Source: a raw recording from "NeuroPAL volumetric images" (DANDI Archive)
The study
The collection adds partially labelled whole-brain volumes to a shared corpus for developing automatic neuron identification in C. elegans. Strain OH16230 carries nuclear GCaMP6s in its neurons plus a multicolour code for naming them. The colour code was imaged separately and is not shown here.

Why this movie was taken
It is one calcium recording of many, not chosen for any event. A young adult hermaphrodite is immobilized in a microfluidic chip and imaged by spinning-disk confocal microscopy. Grey level reports GCaMP6s: a nucleus brightens when its neuron's calcium rises. One panel, nose to the right; the dense cluster is the head ganglia, and the row of nuclei running left is the ventral nerve cord. Each frame is a maximum projection of 12 planes 1.5 µm apart, lightly smoothed, with two volumes averaged (3.3 volumes/s, so about 0.6 s per frame). Pixels are 0.321 µm. The clip lasts 119.4 s, from minutes 2 to 4 of a 15 min recording. Contrast is fixed (gamma 0.7). Depth is lost, nuclei may overlap, and neither motion nor bleaching was corrected, so slow brightness trends need not be calcium. No stimulus is logged; a generic session description mentions optogenetics, but no event is stored.

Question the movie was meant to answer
Which nuclei, if any, change in brightness over these two minutes, when, and do any change together?

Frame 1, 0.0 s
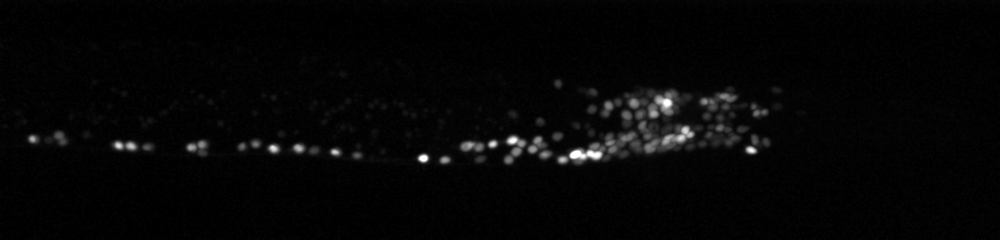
The worm's central nervous system is laid out here: nuclei of the head ganglia surround the pharynx and nerve ring, and a file of motor neuron nuclei extends tailward along the ventral cord. The sparse gap between the most anterior nuclei and the main cluster probably marks the neuropil of the nerve ring, where axons and synapses lie but nuclei do not. These neurons signal largely with graded potentials. Depolarization opens voltage-gated calcium channels, calcium spreads into the nucleus, and GCaMP6s there reports it, smoothed over seconds. In other immobilized worms, without a stimulus, reversal command neurons such as AVA rise together and alternate with forward-promoting cells such as AVB, and A- and B-class motor neurons follow. The recording tests whether such coordinated states appear here.

At the start, nuclei already differ widely. One dorsal head nucleus far outshines its neighbours, as do a tight ventral group at the rear of the head, probably in the retrovesicular ganglion, and several cord nuclei; many others are dim. One dim nucleus has a darker centre, probably its nucleolus, which would exclude the sensor. A single moment cannot separate high calcium from strong sensor expression, so only later changes will show which cells are active. Cell identities remain unassigned without the colour code.

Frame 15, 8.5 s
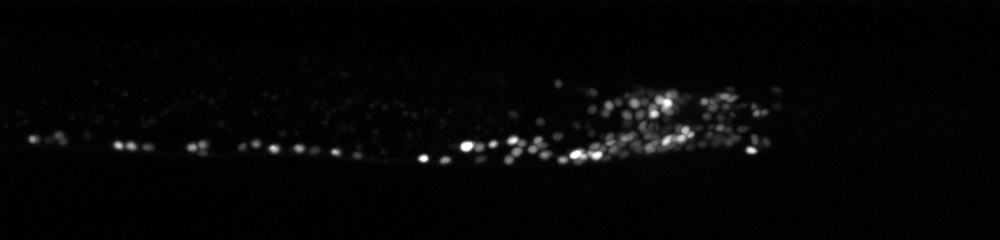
One neuron at the head end of the ventral cord, in or just behind the retrovesicular ganglion, charges up with calcium. Its nucleus climbs from the first frames, nearly triples its signal by 5.5 s and is one of the brightest cells by 7.3 s, where display saturation may hide any further rise. Touching and nearby nuclei do not rise with it, so this is not focus or movement. A ramp lasting several seconds suggests sustained depolarization with continuing calcium entry, although nuclear GCaMP6s would slow even a faster onset. This is the nucleus with the darker centre noted earlier; the centre stays darker as the surrounding nucleoplasm brightens, supporting a nucleolus that excludes the sensor.

Two head neurons also gain calcium steadily, each by about half over the 8.5 s: a mid-dorsal cell behind and below the brightest one, and an elongated ventral ganglion cell. They may share an input with each other or with the cord neuron, but one slow climb does not establish coupling. Several retrovesicular and anterior cord cells lose calcium gradually meanwhile, so activity is already shifting, but no broad switch in motor state is evident.

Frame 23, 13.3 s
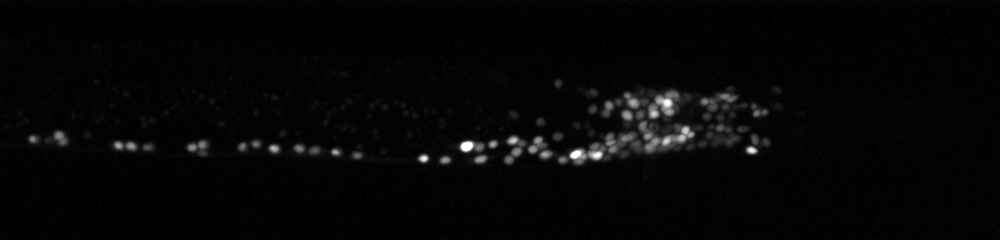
A distributed set of neurons now begins to charge together, the first sign here of a coordinated network event. Two cells start first, near 11 s: one just below the brightest dorsal cell and one beneath the brightest retrovesicular cell. About two seconds later, by 12.7 s, several separate nuclei in the rear dorsal head ganglia and the ventral ganglion have started to brighten, and they climb further by 13.3 s. Many cells between them stay steady, which argues against a focus shift. The early pair may help to start the switch, or only sense its trigger sooner.

The ventral cord joins in: a dim nucleus just ventral to the neuron that ramped earlier rises over the same second or two, as do a few farther back, including one in the most posterior group. Meanwhile a neighbouring pair in the posterior cord has slowly dimmed since 8.5 s. Such near-simultaneous recruitment suggests shared synaptic or gap-junction drive. It resembles the onset of the reversal command state in other immobilized worms, with A-class motor neurons rising as B-class fall, but without identities that is a guess. The earlier ramping cord neuron stays bright, so it began seconds before this group.

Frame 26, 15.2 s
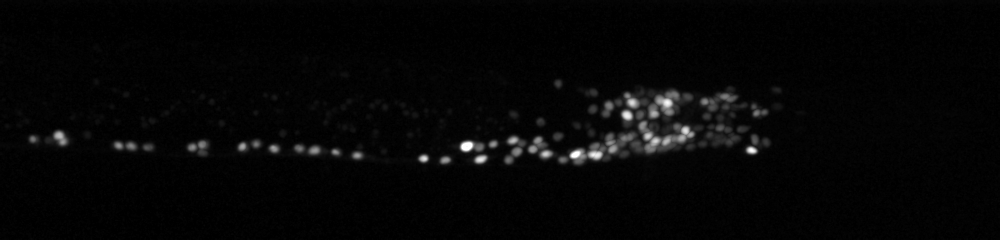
The network now splits into two opposing groups, one still gaining calcium as another loses it. In the rear dorsal head ganglia, two neighbouring neurons climb steadily through 15.2 s, the lower one becoming one of the brightest there. Two adjacent ventral ganglion cells rise with them. Over the same two seconds several head neurons fade, including the brightest dorsal cell, a mid-dorsal cell behind it, the brightest retrovesicular cell and its small anterior neighbour. The early-starting nucleus just below the brightest dorsal cell slips back from its peak but stays above its earlier level, so it may carry an initial overshoot.

In the ventral cord, the cell beneath the early-ramping neuron brightens further, as do several scattered farther back, while the bright neuron just behind the ramping one, and others interspersed along the cord, dim. The ramping neuron's unsaturated rim also begins to lose signal from about 13.3 s, within a second of the group's rise, which hints that the new state opposes it. Opposite changes among near neighbours cannot be bleaching or a focus shift. The pattern strengthens the case for a switch between motor states, perhaps A-class rising against B-class, though direction stays unproven without identities. Falling signals lag, since calcium must be cleared and GCaMP6s must release it.

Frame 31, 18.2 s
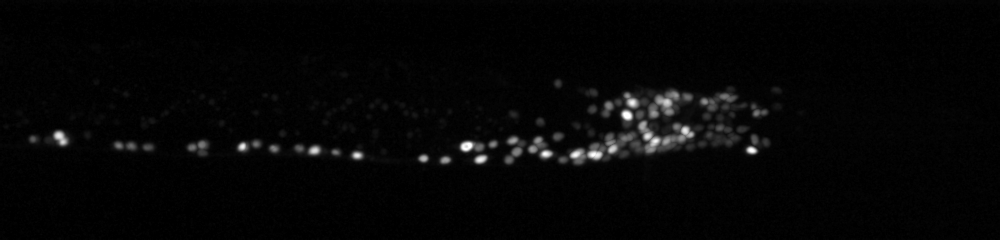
The opposing state set up in the previous seconds is now held and deepened, but its members follow different time courses. In the rear dorsal head ganglia, the lower neuron of the rising pair keeps gaining calcium until its nucleus nears display saturation. Its upper partner levels off after about 15.8 s and slips slightly by 18.2 s. The two adjacent ventral ganglion cells also approach a plateau near 17.6 s, as if calcium entry and clearance were coming into balance. The dorsal neuron that was brightest at the start fades steadily, as does the brightest retrovesicular cell.

Along the ventral cord, several scattered neurons and the posterior group gain calcium while others between them dim, as alternating motor neuron classes might under opposite command drive. The decline of the early-ramping neuron is now plain: its dark centre reappears by 16.4 s as the nucleoplasm leaves saturation. It began to fall as the later group rose and keeps falling while that group stays high, so it is probably not a member and may be inhibited in this state.

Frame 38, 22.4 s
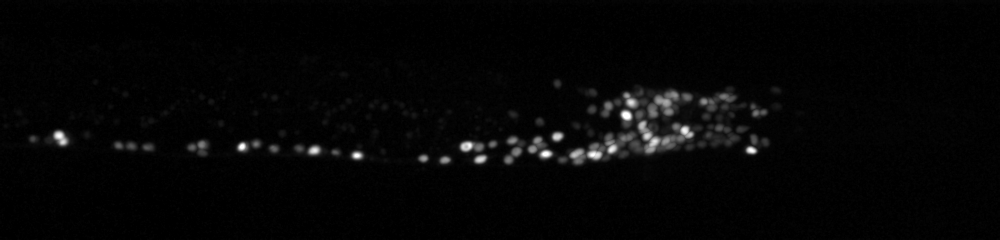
A new neuron joins late while the opposing state holds. It lies apart from its neighbours, just behind the head ganglia and slightly dorsal to the anterior cord. Its calcium edges up by 18.8 s, climbs fastest between 19.4 and 20.6 s, and stays high from about 21.2 to 22.4 s. Nearby nuclei, including two dim ones dorsal to it, barely change, so this is a single-cell calcium rise rather than movement or focus. The plateau suggests sustained depolarization, with calcium entry now roughly matched by clearance.

This cell starts about six seconds after the coordinated group. It may be driven slowly by the new network state, or act independently as a sensory neuron or interneuron; one event cannot decide.

The early-ramping cord neuron keeps declining gradually, and the brightest retrovesicular cell continues to fade. Most rising-group members, including the bright rear dorsal neuron, remain high, so the switch has not reversed.

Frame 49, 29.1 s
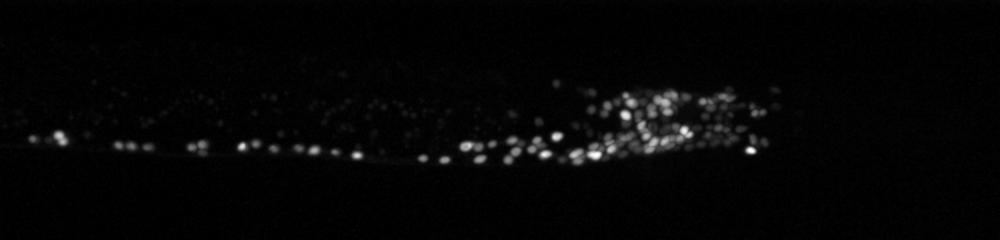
The coordinated state is starting to unwind, and its opponents are recovering. The cord cell beneath the early-ramping neuron weakens first, from about 23 s. In the rear dorsal head ganglia, the upper neuron of the rising pair loses calcium mostly after 26.7 s. The lower one stays near display saturation until about then and dims clearly by 29.1 s; saturation may hide an earlier start. Both of the paired ventral ganglion cells fade as well, while the elongated nucleus anterior to them brightens.

The dorsal neuron that was brightest at the start regains calcium from about 26 s. The brightest retrovesicular cell, which had been fading, reaches its low near 27 s and climbs by 29.1 s. In the ventral cord, several members of the raised set dim, including the bright posterior pair, while the dim cell just behind that pair brightens by 29.1 s. These opposite changes argue against bleaching or focus drift and suggest the network is switching back, possibly from reversal toward forward drive, though identities are unknown. The early-ramping neuron keeps falling, while the late-joining cell remains high, so its activity does not simply mirror the group's.

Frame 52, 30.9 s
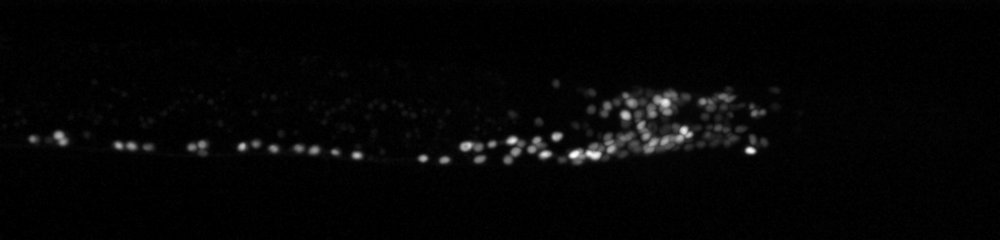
The network keeps switching back, and the recovering group is now climbing fast. The brightest dorsal head neuron of the opening frames, which faded during the raised state, gains about a quarter more calcium signal between 29.1 and 30.9 s. Over the same interval both neurons of the rear dorsal pair keep losing calcium, the lower one falling clearly out of saturation. The brightest retrovesicular cell climbs even more steeply, as does a cell in the anterior cord just dorsal and anterior to the early-ramping neuron. The posterior cord pair and several raised cord cells continue to dim, while cells between them recover in step with the head.

Near-synchronous rise and fall in separate ganglia again points to shared circuit drive, with the opposing group probably released from inhibition or directly excited. The rise is quicker than the decline, as expected if calcium entry outpaces clearance and sensor unbinding. The late-joining cell has begun to fall too, a second or two after most of the raised group, having also joined late, which favours slow drive from that state over independent activity.

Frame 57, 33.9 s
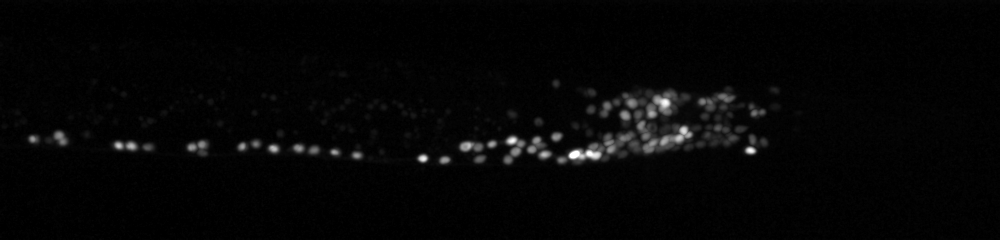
The switch back now consolidates, as the recovering group gains calcium while the previously raised group drains. In the retrovesicular ganglion, the brightest neuron climbs steadily and its saturated area spreads through 33.9 s, so its true peak may be hidden. A small neighbour just anterior to it also brightens strongly, while the broad nucleus farther forward in the same group slips. Farther back, an isolated cord neuron behind the early-ramping cell climbs from about 30.5 s and passes half of its rise near 32.7 s.

Against these gains, the lower rear dorsal neuron keeps fading smoothly, as do the late-joining cell, the cell beneath the early-ramping neuron and the posterior cord pair. Nearby head nuclei hold steady, which argues against focus drift. The gradual losses fit drive that has already ended, with calcium clearance and sensor unbinding setting the pace. The isolated cord neuron trails the brightest dorsal head cell by about two seconds, but most other recovering cord cells keep pace with the head. Its delay therefore looks like a property of that cell or its inputs, rather than of motor neurons generally following command cells.

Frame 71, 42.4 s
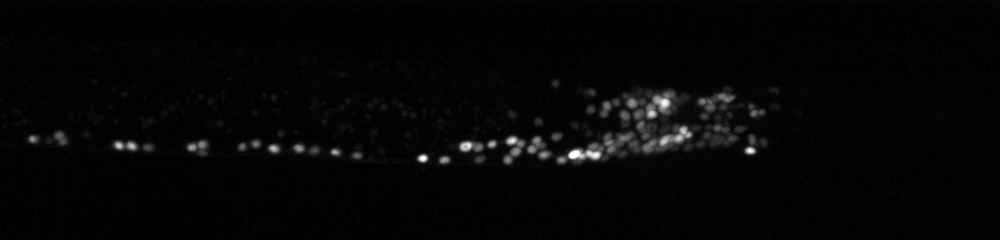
The recovering group now settles into a sustained state, as its opponents continue to lose calcium. In the mid-dorsal head ganglia, a neuron behind and below the brightest cell, slower to recover than that cell, gains calcium through about 37 s and then holds a plateau, as if entry and clearance had come into balance. An elongated ventral ganglion nucleus brightens more modestly over the same seconds. The lower rear dorsal neuron fades smoothly throughout, while its upper partner barely changes, so the pair's decays have separated. The cord cell beneath the early-ramping neuron and the posterior pair also keep draining.

The early-ramping cord neuron reverses its decline near 39 s and brightens again, most clearly from 41.2 to 42.4 s, with its darker nucleolar centre still visible. Its neighbours do not rise with it, so this is probably renewed depolarization of that cell. It resumes only after the raised state has drained away, about eight seconds after the switch back. Its first ramp preceded the coordinated switch by seconds; whether this one does the same will test that link.

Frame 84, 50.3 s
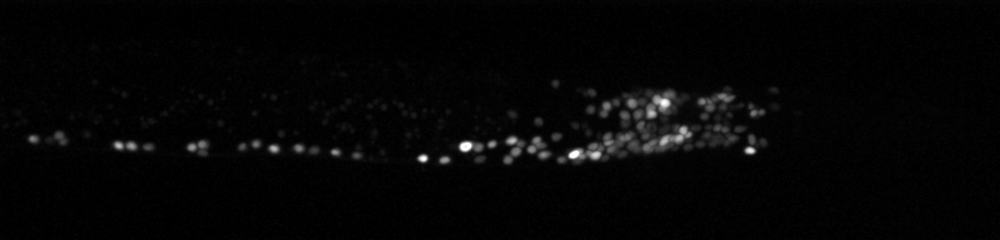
The early-ramping cord neuron charges up a second time while the wider network stays in the state reached after the switch back. Its calcium climbs mostly between 42.4 and 46.1 s, then nears display saturation by 50.3 s, with the nucleolar centre still darker. The slow, seconds-long rise resembles its first ramp and again suggests sustained depolarization. Adjacent cord nuclei do not rise with it, so this is neither focus drift nor a local group event. About eleven seconds after it began to recover, no coordinated rise has followed; the first ramp led the group by at least twelve seconds, so the link remains open.

In the retrovesicular ganglion, the brightest neuron stays near saturation, but the small cell just anterior to it fades, and so does the rear member of the next bright pair, more than its partner. Excitatory drive to these cells is probably waning while calcium is cleared. In the rear dorsal head, the dim cell directly below the lower rear neuron fires a bout of its own, peaking near 45.5 s and gone within a few seconds. Activity within this state is therefore not uniform.

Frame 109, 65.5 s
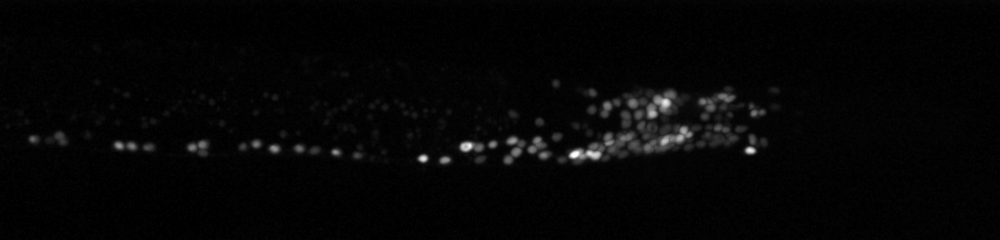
The early-ramping cord neuron completes its second calcium episode without the network switching state. Its nucleus stays at or near display saturation, fullest around 55–56 s, then loses calcium gradually from about 57 s. By 65.5 s the darker nucleolar centre stands out clearly again. Adjacent cord nuclei show no matching rise and fall, so the cell's own drive has probably ended, with calcium clearance and slow sensor unbinding shaping the decline. No coordinated rise has followed in the roughly 26 s since this ramp began, which weakens the idea that this neuron triggers the switch; its first lead may have been coincidence or depended on network state.

In the retrovesicular ganglion, the brightest neuron remains high, while the small cell just anterior to it and the rear member of the next bright pair regain calcium together from about 62 s, peaking near 65 s. The pair's broader partner does not join them. Their earlier fading was therefore interrupted by a shared bout, perhaps from fluctuating common input. The dim cell below the lower rear dorsal neuron also fires another short bout near 62 s. Several posterior cord nuclei dim slightly, but bleaching could contribute to that slow loss.

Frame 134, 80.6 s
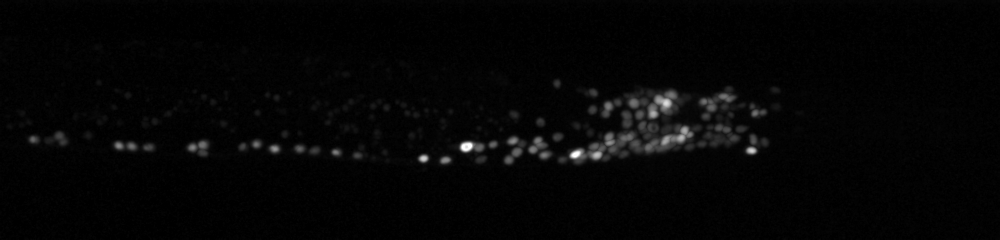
The network stays in its prevailing state while individual neurons change on their own. In the retrovesicular ganglion, the rear member of the bright pair, which had just regained calcium, loses it quickly between 65.5 and 70.3 s and then sinks further. The small cell behind it, which shared that bout, fades with it. The broader partner fades far less, so the two touching nuclei of the pair do not share all their drive. This second drop suggests that the rear cell is active in separate bouts rather than tracking the sustained state. The brightest neuron behind them stays high.

The early-ramping cord neuron starts a third calcium episode before its second has fully drained. Its calcium stops falling near 66.5 s and climbs from about 67 s; the darker nucleolar centre shrinks by 75.8 s and is nearly lost to display saturation by 80.6 s. Adjacent cord nuclei do not rise with it. Its second and third ramps began about 28 s apart, and the first and second at least 39 s apart, so it repeats without keeping a fixed period. The cause may be intrinsic or a private input. The dim cell below the lower rear dorsal neuron adds brief bouts near 68 and 77 s.

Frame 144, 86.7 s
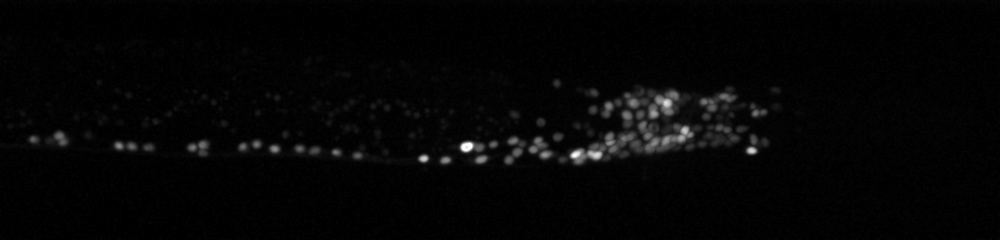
A second coordinated network event begins at the end of this interval, and it starts in stages. First, between about 82 and 85 s, the rear cell of the bright retrovesicular pair and the small cell behind it rise. From about 83.5 s the cell just below the brightest dorsal neuron and the one beneath the brightest retrovesicular cell follow. Those last two also led the first event by about two seconds, so they probably lie near the start of the recruitment. Between 85.5 and 86.7 s several separated neurons in the rear and middle head ganglia gain calcium together, including the upper cell of a stacked dorsal pair, while its lower partner and many neighbours barely change. Along the ventral cord, the cell beneath the early-ramping neuron, scattered cells farther back and the most posterior group brighten too. This recruitment closely resembles the onset near 12.7 s, so the same circuit state is probably returning, perhaps reversal drive; whether it is sustained remains to be seen.

The early-ramping cord neuron peaks near 85–86 s. Its third ramp began about 19 s before this onset, against at least twelve for the first, and the second ramp led to no switch, so its ramps do not set the time of the event.

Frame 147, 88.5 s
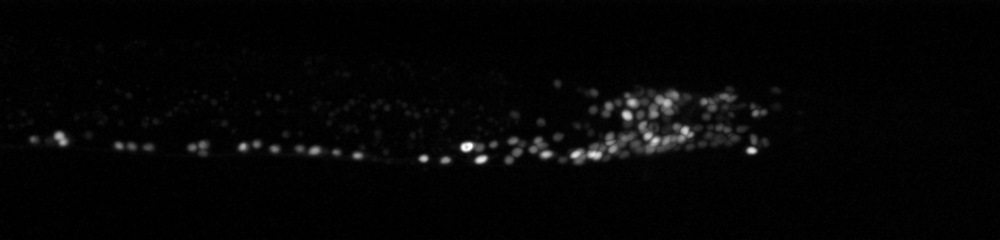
The second event is now a full return of the opposing state, recruiting much the same neurons as the first. In the rear dorsal head ganglia, both members of the earlier rising pair gain calcium steadily through 88.5 s, the lower one more strongly, and the two adjacent ventral ganglion cells climb with them. The early-starting nucleus just below the brightest dorsal cell slips back after about 87 s. It dipped in the same way in the first event, then recovered and fell only when the state ended, so it is probably an early member with an initial overshoot.

The brightest retrovesicular cell fades. In the ventral cord, the cell beneath the early-ramping neuron, scattered cells farther back and the posterior pair brighten while cells between them dim. This repeated split favours stable circuit wiring over chance, and fits A-class motor neurons rising as B-class fall, though identities are still unknown.

The early-ramping neuron's nucleolar centre becomes clearer as its calcium falls from about 86.5 s. This is the second time that its decline has begun within about a second of the group's rise, which suggests that the raised state, or whatever triggers it, ends its bout.

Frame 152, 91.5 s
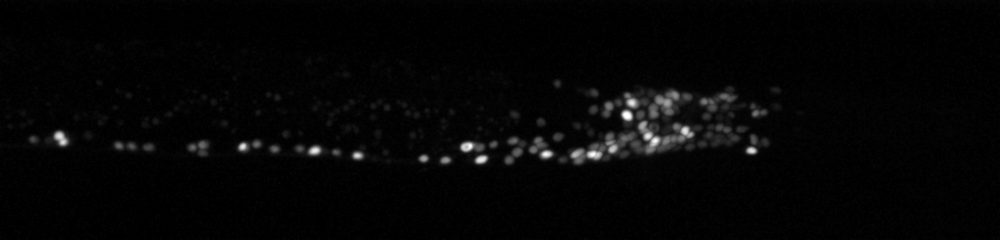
The returning state now reaches full strength, and its members repeat the time courses of the first event. In the rear dorsal head ganglia, the lower neuron of the pair keeps gaining calcium, nears display saturation by 90.3 s and stays there, while its upper partner levels off at about the same time. The adjacent ventral ganglion cells also rise and flatten by about 91 s, as if calcium entry and clearance were again balancing.

The isolated neuron just behind the head ganglia that joined late in the first event is still dim at 91.5 s, about five seconds into the state. It stayed dim for nearly six seconds last time, so its silence here is consistent with the same delay but does not yet show it.

Several mid-cord neurons brighten further, while the brightest retrovesicular cell keeps fading. The early-ramping neuron loses calcium, its nucleolar centre widening into view, so it again falls as the others hold. A second decline starting with the group's onset makes inhibition linked to this state more likely than a chance end of its own bout, though two cases cannot prove it.

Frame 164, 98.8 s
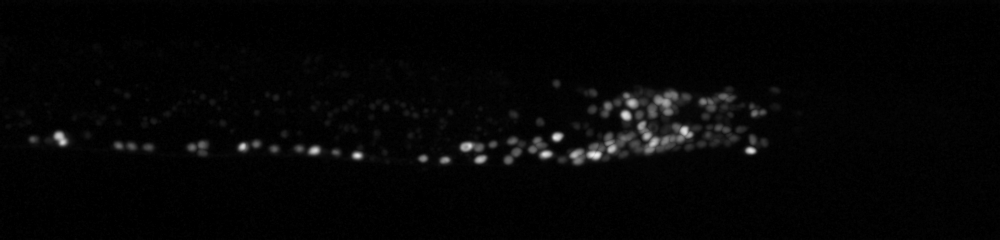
The late-joining neuron behind the head ganglia is recruited again, shortly before the raised state begins to fail. Its nucleus is still dim at 91.5 s, climbs fastest from 92.7 to 93.9 s, peaks near 97 s and slips by 98.8 s. Its neighbours stay steady, so this is its own calcium rise. It starts about 6 s after the second onset and about 5.5 s after the first. That repeat strengthens the case for slow synaptic or modulatory drive from the network state, though two events cannot prove it.

The cord cell beneath the early-ramping neuron dims first, from about 93 s, as it also led the decline last time. Both rear dorsal neurons hold to about 96 s and then fall together by 98.8 s, along with the ventral ganglion cells and several cord cells. The opposing group has begun to recover: the brightest dorsal and brightest retrovesicular cells reach their lows near 96–97 s and are climbing by 98.8 s. The network is therefore already switching back, sooner than in the first event. The early-ramping neuron keeps draining.

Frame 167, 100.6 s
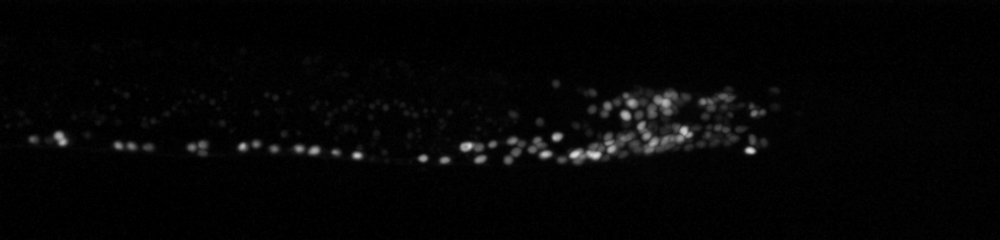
The network continues its second switch back, as the raised group loses calcium and its opponents recover. In the rear dorsal head ganglia, both members of the pair fade steadily from 98.8 to 100.6 s, as do the adjacent ventral ganglion cells. The brightest dorsal neuron ahead of them gains calcium over the same two seconds, and the brightest retrovesicular cell climbs by about a third.

In the ventral cord, the cell beneath the early-ramping neuron, the posterior pair and a bright mid-cord cell dim, while that mid-cord cell's immediate neighbour brightens. These opposite changes argue against bleaching or focus drift and fit reciprocal drive, perhaps to A- and B-class motor neurons. Measured between half-rise and half-fall, the raised state lasted about 11–13 s in most of its head and cord members, compared with 15–17 s the first time. The late-joining neuron also declines, again consistent with dependence on that state.

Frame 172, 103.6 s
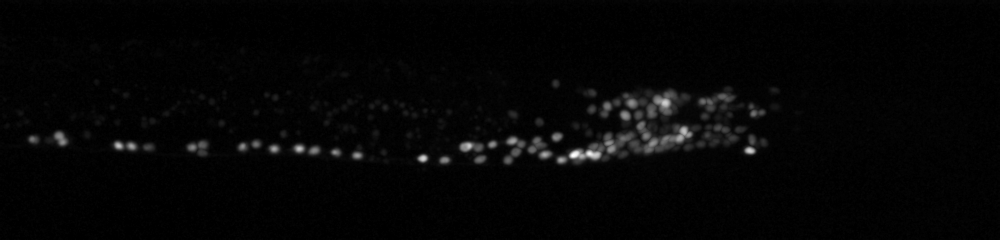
The network completes its second switch back, with the recovering group recruited much as before. The brightest dorsal head neuron gains calcium most sharply by 101.2 s and climbs more gently to about 103 s, while the brightest retrovesicular neuron rises until its nucleus nears display saturation. Most recovering cord cells pass half of their rise between about 100.6 and 102 s, nearly in step with these head cells. The isolated cord neuron behind the early-ramping cell comes later, brightening mainly between 101.8 and 103.0 s. It trailed the brightest dorsal cell by a similar two seconds or so in the first switch back. Because other cord cells do not share the lag, it probably reflects that neuron's own inputs or slower integration, not a general delay from command cells to motor neurons.

Both rear dorsal neurons, the adjacent ventral ganglion cells, the cord cell beneath the early-ramping neuron, the late-joining cell and the posterior cord pair all keep fading. Their smooth decline suggests that excitation has ended and that calcium clearance and sensor unbinding now set the pace. The early-ramping neuron keeps its dark nucleolar centre, with no clear sign of a fourth ramp.

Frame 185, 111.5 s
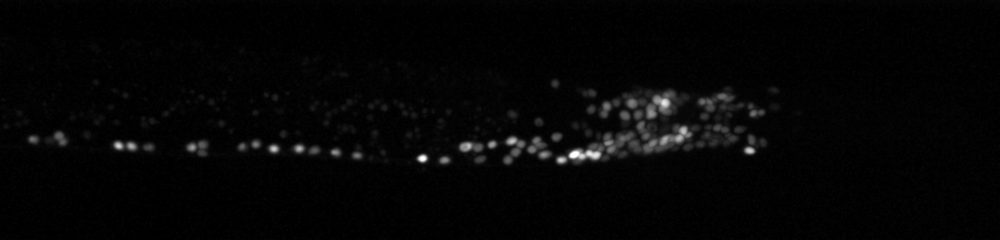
The network settles into its post-switch state, recruiting a slower set of cells as the earlier raised group drains. In the mid-dorsal head ganglia, the neuron behind and below the brightest cell gains calcium gradually from about 105.5 s and is still climbing at 111.5 s. An elongated ventral ganglion nucleus rises alongside it. Both also followed the first switch back, but the mid-dorsal cell trailed the brightest dorsal cell by about 4 s then and by nearly 10 s now. Slow recruitment thus recurs in this state, but its delay is not fixed, which fits gradual integration or a variable extra input better than a set relay.

The isolated cord neuron behind the early-ramping cell climbs further to near saturation by about 108 s and stays there, while the brightest retrovesicular cell remains high. A nucleus just behind that cell also regains calcium steadily. Both rear dorsal neurons, especially the lower, fade mostly before 108 s and then slow, as expected when calcium clearance and sensor unbinding approach baseline. The cord cell beneath the early-ramping neuron also dims. The early-ramping neuron reaches its low near 109 s, with no clear fourth ramp yet.

